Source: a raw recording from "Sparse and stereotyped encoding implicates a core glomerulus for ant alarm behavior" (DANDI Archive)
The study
The authors image the antennal lobe, the brain's first smell centre, in living clonal raider ants (Ooceraea biroi) to ask how alarm pheromones are represented across its glomeruli and how alike this is between individuals. Transgenic ants (ie1-DsRed, ObirOrco-QF2, 15xQUAS-GCaMP6s) express the calcium indicator GCaMP6s in olfactory sensory neurons, whose axons end in the glomeruli.

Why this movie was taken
It is one of many recordings of ants given alarm pheromones, general odorants or paraffin oil (negative control); this ant belongs to the unilateral alarm pheromone set. A worker 91-98 days into adulthood received 3% 4-methyl-3-heptanone from 2.3 to 7.3 s. Right antennal lobe; up is lateral, right anterior, but the picture may be rotated or mirrored. Left panel: GCaMP6s fluorescence (brighter when calcium rises), dim planes brightened. Right panel: rise over the first two volumes, largest among planes, black 0% or less to white +179%; falls are not shown, and movement or depth drift can cause speckle, patches or bright edges. Two-photon maximum projection of 8 of 33 planes, 35-140 µm deep; sideways shifts corrected, bleaching not. 40 volumes at 0.83 per second, 0-47.18 s; 0.385 µm per pixel. The recording was not chosen for its content and may be uneventful.

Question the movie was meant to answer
Does calcium in the sensory axons change around the odour pulse, and if so where, when and for how long?

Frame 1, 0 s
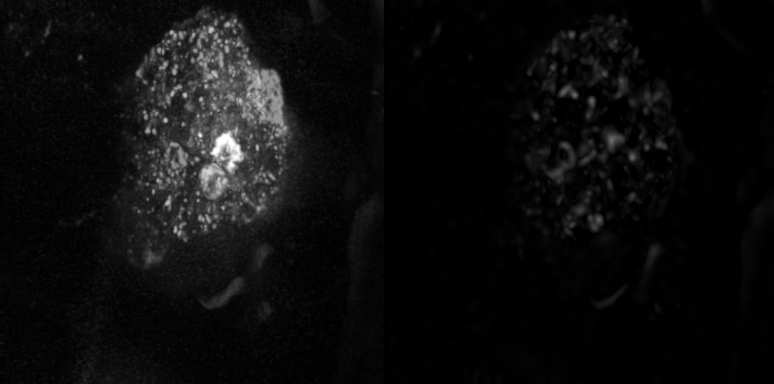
The antennal lobe here is at rest, seconds before 4-methyl-3-heptanone, one of this ant's alarm pheromones, reaches the antenna. Olfactory sensory neurons expressing the co-receptor Orco send axons from the antenna into the lobe, where, as known from other insects, those sharing a receptor generally converge on one glomerulus and synapse with projection neurons and local interneurons. When odour opens the receptor channels, spikes travel down the axons and calcium enters their terminals, so GCaMP6s reports the input to the lobe rather than its output. The pulse tests whether this pheromone recruits a few glomeruli or many; in other clonal raider ants it recruits only a handful of about 500 (PMC11265976).

The lobe stands out as an oval, densely labelled neuropil against mostly dark surrounding brain. Two neighbouring glomeruli within it and a patch along one edge already shine strongly. That could mean high resting calcium, more indicator or denser axon terminals; brightness alone cannot say which, and the core of the brighter glomerulus already saturates the picture, so a small rise there could go unseen. The many small puncta are probably axon bundles or varicosities, although some could be indicator aggregates. The change map shows only weak, scattered patches and partial rings across the lobe; because this volume is part of its own baseline, they most likely reflect noise or slight movement, with no focal response yet.

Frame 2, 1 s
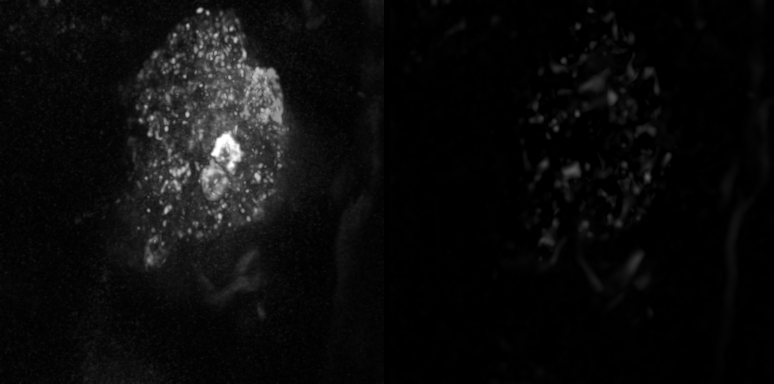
The sensory axons are still at rest, with the pheromone about a second away, and no glomerulus shows a convincing calcium rise. The weak patches in the change map have swapped places: the ring and spots seen earlier have faded, while others appear between them. Both volumes make up the baseline, so anything brighter in one must be dimmer in the other.

Tissue movement in depth probably explains most of this, since the puncta rearrange across the lobe, a small glomerulus at one tip becomes clearer, and strands and a border outside the lobe change too. Brain movement from muscle contraction or haemolymph pumping could do this, though spontaneous firing in a few axons cannot be excluded. The two strongly labelled glomeruli keep their shape and brightness, so their input looks steady. A real odour response should stand out above this flicker, fill a glomerulus and last several volumes.

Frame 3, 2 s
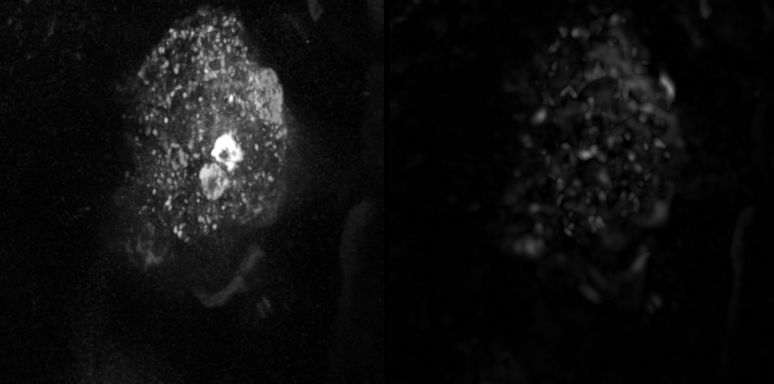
The antennal lobe is moving more than it is responding: at about the moment the pulse begins, no glomerulus shows a clear odour-driven calcium rise. The pheromone must still cross the air and enter the pores of the antennal sensilla before the sensory neurons fire, so little input is expected yet.

The tissue has probably shifted in depth, back toward where it lay at 0 s after a brief excursion at 1 s. The small glomerulus at the lobe's tip has blurred, puncta nearby have thinned, the densely labelled patch at the edge looks smoother, and strands outside the lobe have moved. A thin crescent in the change map hugs that patch's outer border, as a displaced edge would, instead of filling it. The faint haze between the puncta could be an early, weak input, but this is the first volume outside the baseline, so movement and noise can also raise the map more broadly. The two strongly labelled glomeruli brighten by roughly a tenth, and the lobe as a whole brightens slightly with them, which fits a change of depth better than odour input at this moment.

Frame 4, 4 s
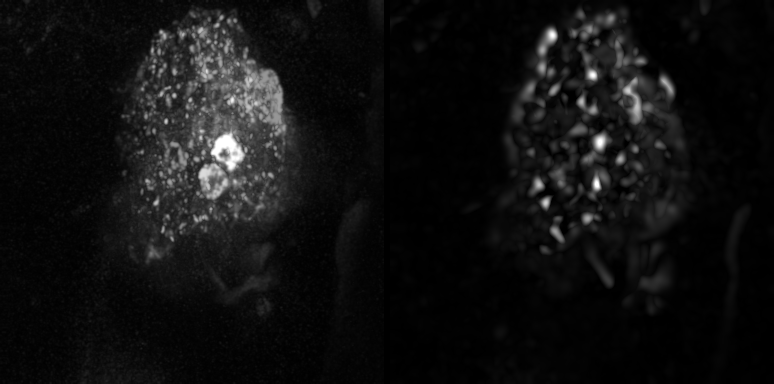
The brain is shifting now that the pheromone has been on for over a second, and the movement hides any early calcium rise in the sensory axons. The antennal lobe's outline has widened on the side away from the densely labelled edge patch, its puncta have rearranged, and the strands outside the lobe have changed shape, so different tissue has probably moved into the imaged planes. The change map has brightened sharply, but as small spots scattered across the whole lobe and as rims along its border. Input to a glomerulus should instead fill a compact, rounded territory.

One exception to watch is a curved band just inside the edge patch, where the neuropil may also look slightly brighter; it could be the start of a local response or a displaced border. The two strongly labelled glomeruli show no clear whole-body rise. The ant may be moving in reaction to the alarm pheromone, but the shifts began before the pulse, so that remains a guess.

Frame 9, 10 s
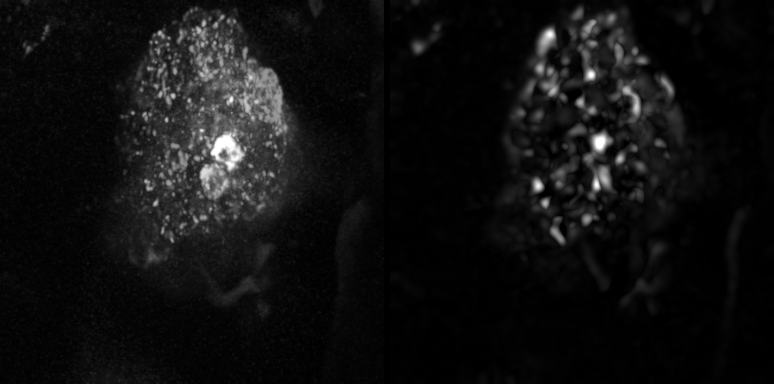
A small, glomerulus-sized territory now gives a pulse-locked calcium rise, although the antenna's other inputs are hard to read because the antennal lobe has settled into a shifted position that fills the change map with false spots. Across the lobe from the edge patch, just inside the far border, a patch about 7 µm wide brightens at 5 s. It climbs from about +30% just after the shift to about +75% at 7-8 s and is still near +70% at 10 s. Most spots elsewhere took their places in one step at 4 s, so that step cannot explain a patch that fills in afterwards, though smaller drift may add to it. In another trial of this same ant with the same odour, the matching territory rises at the same time, and it stays silent when the ant smells 6-methyl-5-hepten-2-one. Sensory axons sharing a receptor for this pheromone probably converge here.

A broad strip on the dimmer strongly labelled glomerulus starts later, at about 7 s, and reaches about +100% at 10 s. The repeat trial shows a similar slow rise there, so it may be a second input, though drift in this larger, smoother-looking glomerulus could contribute. The narrow streak beside it, the curved band inside the edge patch and most of the compact spot beside the brighter glomerulus arrived with the 4 s step and fit displaced tissue; the spot's further growth to 8 s is ambiguous.

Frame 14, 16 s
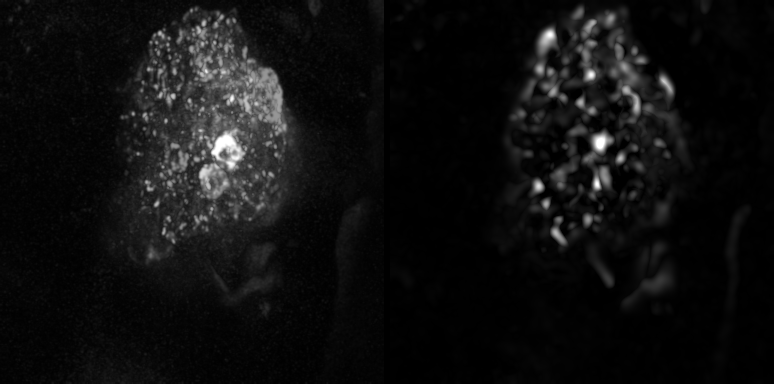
The input from the responding sensory axons is fading but outlasts the odour: almost 9 s after the pheromone ended, the patch across from the edge patch has fallen from about +75% to +50-55%, and the broad strip on the dimmer strongly labelled glomerulus has passed a peak near 12 s. Calcium clearing slowly from terminals, or firing that continues while pheromone lingers on the antenna, could stretch the response this way.

The compact spot beside the brighter glomerulus, the narrow streak on the dimmer one and the arc inside the edge patch do not share this decline. Their plateau fits tissue resting at a new depth better than calcium, and it gives a useful contrast, because drift alone should not dim the patch while its neighbours stay fixed.

Brief movements continue. At about 12 s a patch lights up at the lobe margin near the outside strands and largely fades by the next volume, while those strands change shape, so displaced tissue is more likely than axonal input. A faint haze beside the edge patch becomes stronger from about 11-12 s and persists. It could be late, weak input, but tissue movement could also produce it.

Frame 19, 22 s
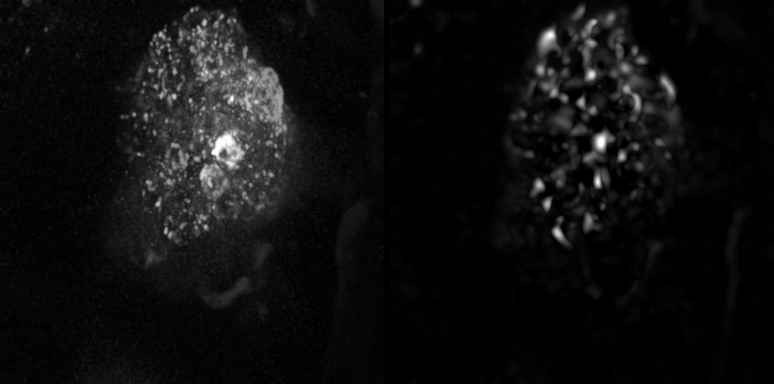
A second territory, separate from the pulse-driven patch, now gives a brief calcium-like event. At about 18 s a rounded patch some 7 µm wide brightens within one volume, about 15 µm farther inside the lobe, then fades over the next three; about half of the rise remains at 22 s. Fast onset, slower decay and a filled shape fit a burst of spikes in sensory axons converging on one glomerulus, with GCaMP6s reporting the calcium as it clears. The surrounding spots barely change, so movement is a weaker explanation, though strands outside the lobe are still shifting.

Because it starts nearly 11 s after the pheromone ended, spontaneous firing is more likely than a direct odour response; leftover odour or another stimulus cannot be excluded.

The pulse-driven patch stays near +50% without further clear decline, and the broad strip on the dimmer strongly labelled glomerulus keeps weakening unevenly. The spot beside the brighter glomerulus, the narrow streak and the arc inside the edge patch hold their shape, strengthening the case for displaced tissue there. The haze beside the edge patch is still weak and fluctuating.

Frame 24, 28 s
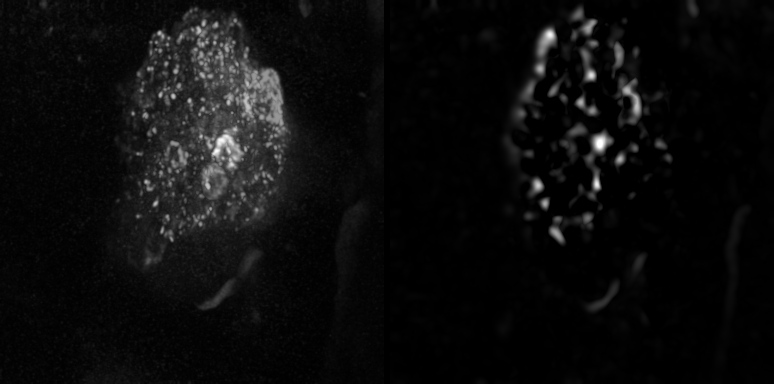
The pulse-driven calcium continues to drain from the responding terminals: the patch across from the edge patch falls to about +45% at 23-24 s and below +30% by 27 s, some 19 s after the pheromone ended, while the compact spot and arc hold.

Brain movement is otherwise the main change. The margin patch beside the outside strands lights up at 23 s, weakens, then returns at 27 s; both times the strands take nearly the same V shape. Such paired returns suggest tissue swinging between positions, perhaps through muscle contraction or haemolymph pumping.

At 28 s the lobe shifts more strongly within one volume: its puncta rearrange, the whole lobe dims by about a tenth, the brighter strongly labelled glomerulus dims by a fifth and loses its ring-like outline, and the edge patch changes shape. The haze beside that patch, which strengthened at 23 and 27 s, vanishes together with the patch's outer crescent. The remnant of the 18 s event had stopped fading and disappears in the same step. When so much of the tissue leaves the imaged planes at once, these losses cannot tell calcium from displacement; either signal would disappear.

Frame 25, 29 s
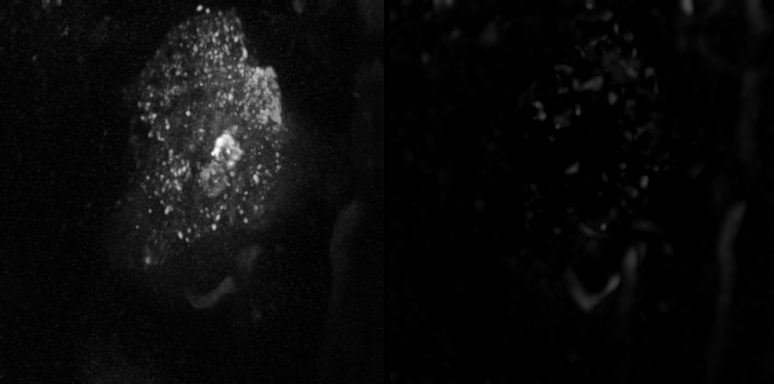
The antennal lobe has swung back, within one volume, to the position it held at 1 s, before the pulse, and the false responses disappear with it. The compact spot beside the brighter strongly labelled glomerulus, the narrow streak on the dimmer one and the arc inside the edge patch all go out together, while the lobe outline narrows and its puncta rearrange. Calcium cleared from separate groups of sensory terminals would not be expected to vanish in such exact step, and GCaMP6s itself releases calcium slowly, so these three were displaced tissue. The pulse-driven patch is different, since it had already been declining for about 20 s before this step; its complete absence now may owe something to the change of depth.

The near-empty map does not mean that the axons have simply returned to baseline. Compared with 1 s, at nearly the same position, the lobe is about a fifth dimmer and the two strongly labelled glomeruli are dimmer by about a quarter and a third. The map hides such falls, which could come from bleaching, lower resting calcium or imperfect realignment. No strong input remains about 22 s after the odour ended, but a weak one could be masked by this dimming. Outside the lobe, the V-shaped strand shows that the realignment is incomplete.

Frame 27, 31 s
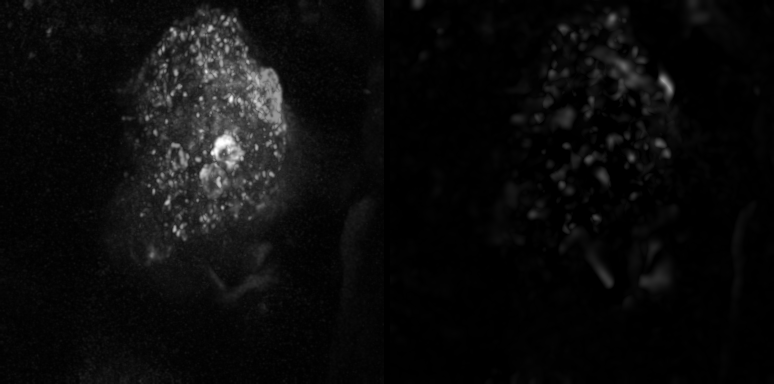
The antennal lobe now moves to the other position it occupied early in the recording, the one of 0 and 2 s, over two volumes, 23-24 s after the pheromone ended. At 30 s the haze beside the edge patch flares while the margin patch by the outside strands lights up. By 31 s the margin patch is gone, the haze is weaker and stretched, the edge patch looks smoother with its outer crescent bright again, and puncta and strands have rearranged.

The haze returns one volume before the crescent, so the two need not share one displacement. Yet it strengthened with the margin patch at 23, 27 and now 30 s, so movement still probably contributes, though brief local input cannot be excluded.

A faint rounded patch reappears over or beside the territory of the 18 s event and persists. It could be calcium still clearing there, seen again now that the tissue has returned, but amid this motion it cannot be called another burst. The broad strip on the dimmer strongly labelled glomerulus also shows briefly, strongest at 30 s at about +45% and weaker by 31 s, while the narrow streak and compact spot stay absent. This may be the last of its slow signal crossing the imaged planes, or movement alone. The pulse-driven patch stays near +10%, and neither strongly labelled glomerulus shows a whole-body rise.

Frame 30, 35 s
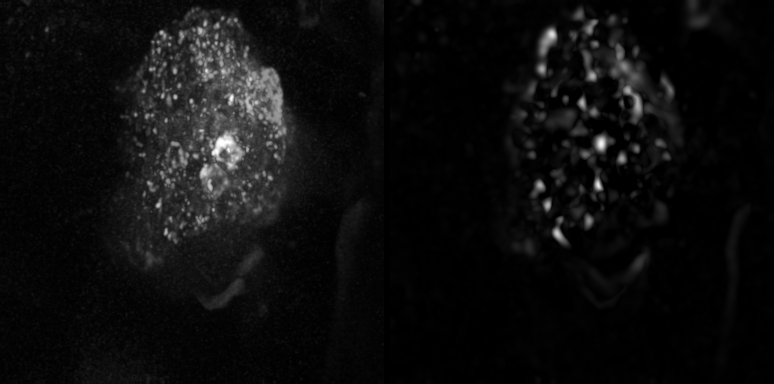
The antennal lobe swings back by 35 s into the displaced position it held from about 4 to 27 s, and this return separates false responses from real ones. The compact spot beside the brighter strongly labelled glomerulus, the narrow streak on the dimmer one and the arc inside the edge patch all reappear within one volume, about 28 s after the pheromone ended. Separate groups of sensory axons are unlikely to switch on together in the same shapes without a stimulus, so these are displaced tissue.

The patch across from the edge patch does not come back with them. In this same position it stood near +75% at 7-8 s and now reaches only about +12%, so its earlier rise was very probably pheromone-driven calcium that has since cleared. The broad strip on the dimmer glomerulus, near +100% at 10-12 s, is likewise almost absent, which supports a slower second response.

Smaller movements precede the step: the outside strands alternate between two shapes at 31-34 s, probably from muscle contraction or haemolymph pumping. The margin patch flashes at 33 s just as the haze beside the edge patch strengthens, their fourth pairing since 23 s, which again favours motion. Yet the haze and the faint rounded patch over the 18 s territory both survive the large step, so weak, fluctuating local input remains possible. Neither strongly labelled glomerulus shows a whole-body rise.

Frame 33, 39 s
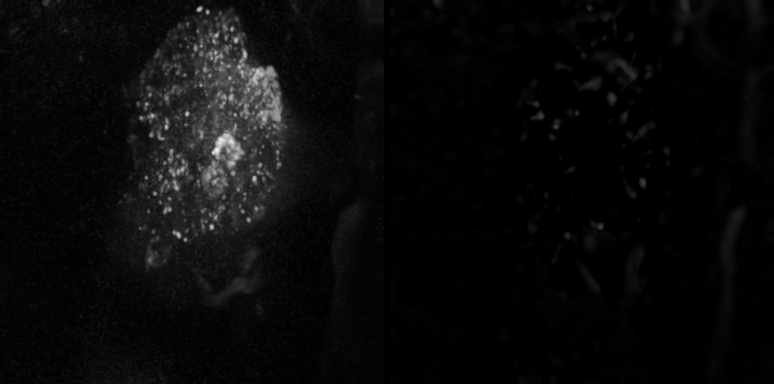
The antennal lobe returns within one volume, at 39 s, to near its 1 s position, before the pulse, and the false responses collapse together for a second time. The compact spot, the narrow streak and the arc all vanish as the lobe outline narrows and the small glomerulus at its tip sharpens again. Just before this, from 36 to 38 s, the spot and the edge patch's outer crescent both grow, which suggests the tissue drifted further before swinging back, probably through muscle contraction or haemolymph pumping. Through the whole displaced spell the pulse-driven patch stays below +20%, so its calcium has not returned.

The faint rounded patch over the 18 s territory behaves differently: it fades from 35 to 38 s while most neighbouring spots hold their places. This could be calcium clearing from a small group of terminals, though that same drift could also dim it. The haze beside the edge patch weakens by 38 s, leaving a faint arc toward the tip at 39 s.

With the planes nearly realigned about 32 s after the odour ended, neither strongly labelled glomerulus shows a rise; both are about a third dimmer than at 1 s. No strong sensory input is evident, although this overall dimming would hide a weak one.

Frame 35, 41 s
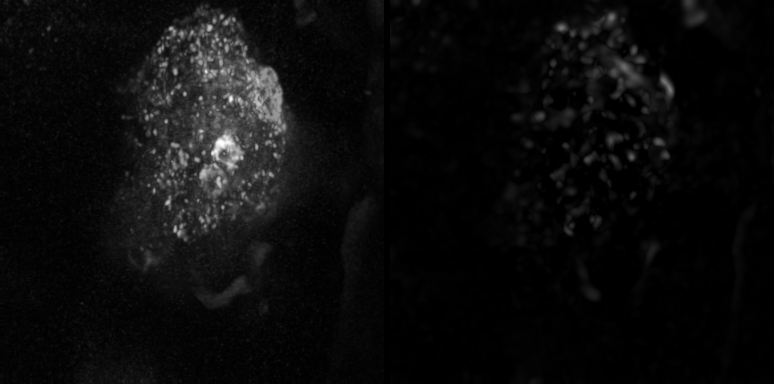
The antennal lobe holds near its 1 s position for only about one volume before moving again, 33-34 s after the pheromone ended. At 40 s most puncta stay in place, yet the haze beside the edge patch flares into a diagonal streak. The outside strands bend and a band brightens along the lobe border nearest them, but the margin patch that accompanied earlier flares stays dark, so that pairing is broken.

The streak crosses the edge patch and fades at about the lobe border. Its bright core lies inside the neuropil, where sensory axons could have fired, and the fluorescence there rises by about a tenth. The bending strands still leave a brief twitch as an alternative. Since planes are scanned in sequence, such a twitch could disturb only some depths, so the pixels cannot decide between the two.

By 41 s the whole lobe has shifted close to its 0 s position: spots spread throughout it, the edge patch smooths and regains its outer crescent, and the small glomerulus at the tip blurs. The haze weakens but remains. Neither strongly labelled glomerulus shows a filled rise, so there is still no sign of widespread sensory input.

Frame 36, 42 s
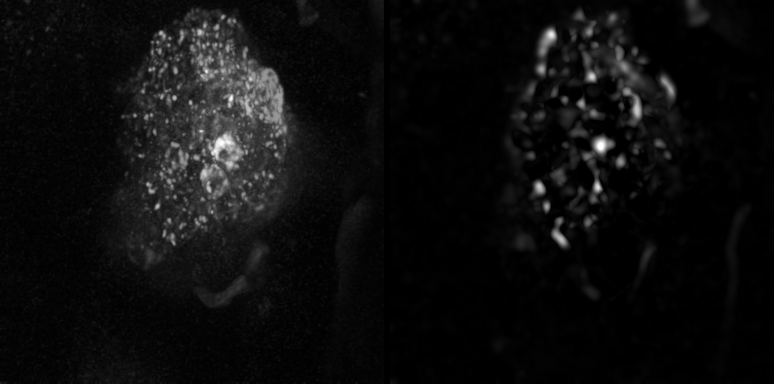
The antennal lobe completes its move back into the displaced position by 42 s, about 35 s after the pheromone ended, and the set of false responses appears for a third time. The compact spot beside the brighter strongly labelled glomerulus, the narrow streak on the dimmer one and the arc inside the edge patch reappear within one volume. Meanwhile the lobe outline widens on the side away from the edge patch and a bright rim forms there. The 41 s volume, which resembled 0 s, was therefore probably a halfway position, as muscle contraction or haemolymph pumping shifted the brain. The pulse-driven patch and the broad strip again stay near baseline, a second sign that their earlier rise was not a property of this position.

The haze beside the edge patch, in contrast, keeps its place and roughly its strength while the puncta around it rearrange. A single brief twitch cannot by itself account for a haze lasting three volumes. Weak, fluctuating input from local sensory axons remains possible, but its timing does not tie it to the pulse. Neither strongly labelled glomerulus fills with calcium signal.

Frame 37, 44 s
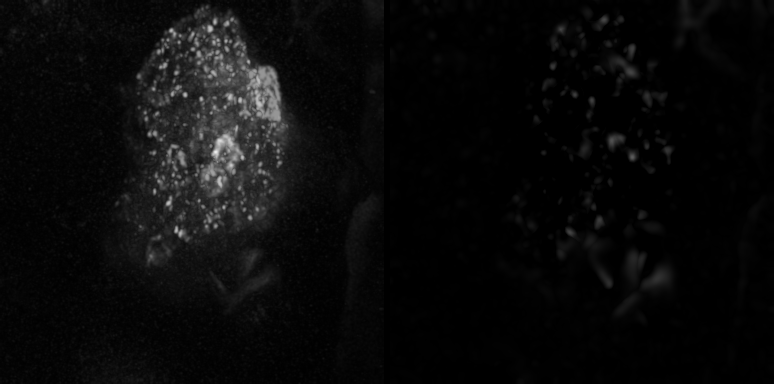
The antennal lobe swings back toward its resting position within one volume, about 36 s after the pheromone ended, and the false responses collapse together for a third time. The compact spot, the narrow streak, the arc and the edge patch's outer crescent all go out as the lobe outline narrows. Weaker spots now lie over the brighter strongly labelled glomerulus without filling it, and the outside strands fan into a V, so realignment is incomplete.

The displaced position was held for more than 20 s at first, but only briefly the last two times. Such irregular dwell times fit sporadic muscle contraction better than the rhythmic haemolymph pumping I also suggested, though this remains a guess.

The haze beside the edge patch shrinks and dims but keeps its place through this step too. Weak local axonal input therefore stays possible, although the V-shaped strands, which often accompany it, leave motion as an alternative. Neither reading ties it to the pulse.

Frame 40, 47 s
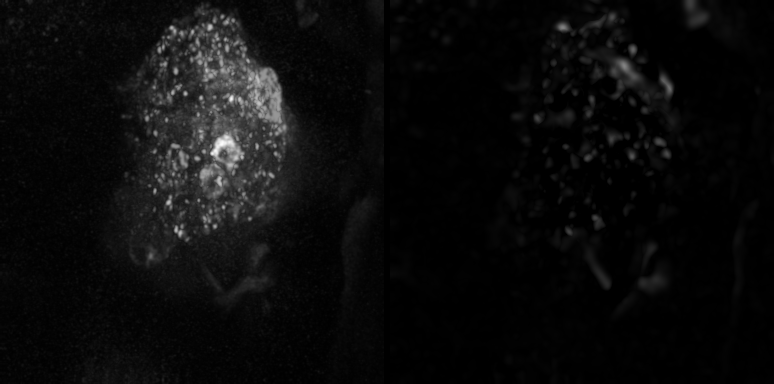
The antennal lobe rests near its 1 s position at 45-46 s, then moves toward its 0 s position as the recording ends, about 40 s after the pheromone stopped. At 45 s the false responses are absent and the haze beside the edge patch has broken into faint fragments. At 46 s the haze flares while most of the lobe stays quiet, and the faint rounded patch over the 18 s territory brightens slightly too. Both persist at 47 s, when spots spread across the lobe and the edge patch's outer crescent returns.

A flare that precedes the wider shift would fit brief firing in a few groups of sensory axons. However, the outside strands join into a V and the small tip glomerulus changes to a faint ring in the same volume, so movement affecting only some depths remains plausible.

Neither strongly labelled glomerulus shows a filled rise; both end about a third dimmer than soon after the pulse began, through bleaching, depth or lower calcium. The pulse-driven patch is silent at the end. This recording therefore does contain a probable pulse-locked calcium response, small and confined, beneath a much larger pattern made by movement.

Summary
Olfactory sensory neurons send axons from the antenna into glomeruli of the antennal lobe, where GCaMP6s reports calcium entering their terminals: the lobe's input, not its output. In this ant, brain movement fills the map, but a small response to 4-methyl-3-heptanone (2.3-7.3 s) can be separated from it. By 4 s the lobe had moved, probably in depth, to a position held until about 27 s and revisited at 35-38 and 42 s. A compact spot, a narrow streak and an arc came and went with that position, as displaced tissue would. A patch about 7 µm wide, across the lobe from the edge patch, behaved differently. It rose from 5 s, after the step, reached about +75% at 7-8 s, faded over some 20 s and stayed low when the same position returned. A broad strip on the dimmer strongly labelled glomerulus rose later, from about 7 s, peaked near 10-12 s and also failed to return. Two further signals are not tied to the pulse: a rounded patch that brightened at 18 s, and a haze beside the edge patch that fluctuated from about 11 s. The two strongly labelled glomeruli showed no odour-driven whole-body rise and ended about a third dimmer, a fall the map cannot show.

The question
Yes, probably, in very few places. The patch began to rise about 2.5 s after odour onset, peaked as the odour ended, held near +50% until about 22 s, and fell below half its peak at about 25 s. The strip began about 5 s after onset and lasted perhaps as long, less certainly. Three checks support them: volumes in the same tissue position before or after the response lack most of it; another trial of this ant with the same odour shows matching territories and timing; and a trial with 6-methyl-5-hepten-2-one shows neither. Such sparseness agrees with other clonal raider ants, where the median was two to four responding glomeruli of about 500 (PMC11265976). Amplitudes are rough, because the two-volume baseline was itself taken at two positions. Weak responses elsewhere, or in planes not shown, could have been missed.

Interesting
First, the patch outlasts the pulse by more than 15 s. Lingering odour, persistent firing or slow calcium clearance could explain this. Confidence that it is a response is fairly high; its cause is a guess. Pulses of different lengths with electrical recording from the antenna would separate them.

Second, the 18 s patch rose fast and decayed slowly while neighbouring spots barely changed, as in a spontaneous burst within one glomerulus. The haze could be similar intermittent firing: it flares at 40 and 46 s with the lobe close to its 1 s position, but often while the outside strands bend. Spontaneous events are reported in pupal sensory neurons of this ant (PMC13733831); in adults this needs long odour-free recordings with a calcium-insensitive marker. Confidence is low to moderate for the patch and low for the haze.

Third, the lobe revisits at least three positions with irregular dwell times, two of them already present in the baseline, perhaps through sporadic muscle contraction. The switching is fairly certain; its cause is a guess, because movement preceded the pulse. Filming muscles and legs during pheromone and paraffin oil trials would test whether alarm pheromone increases it.

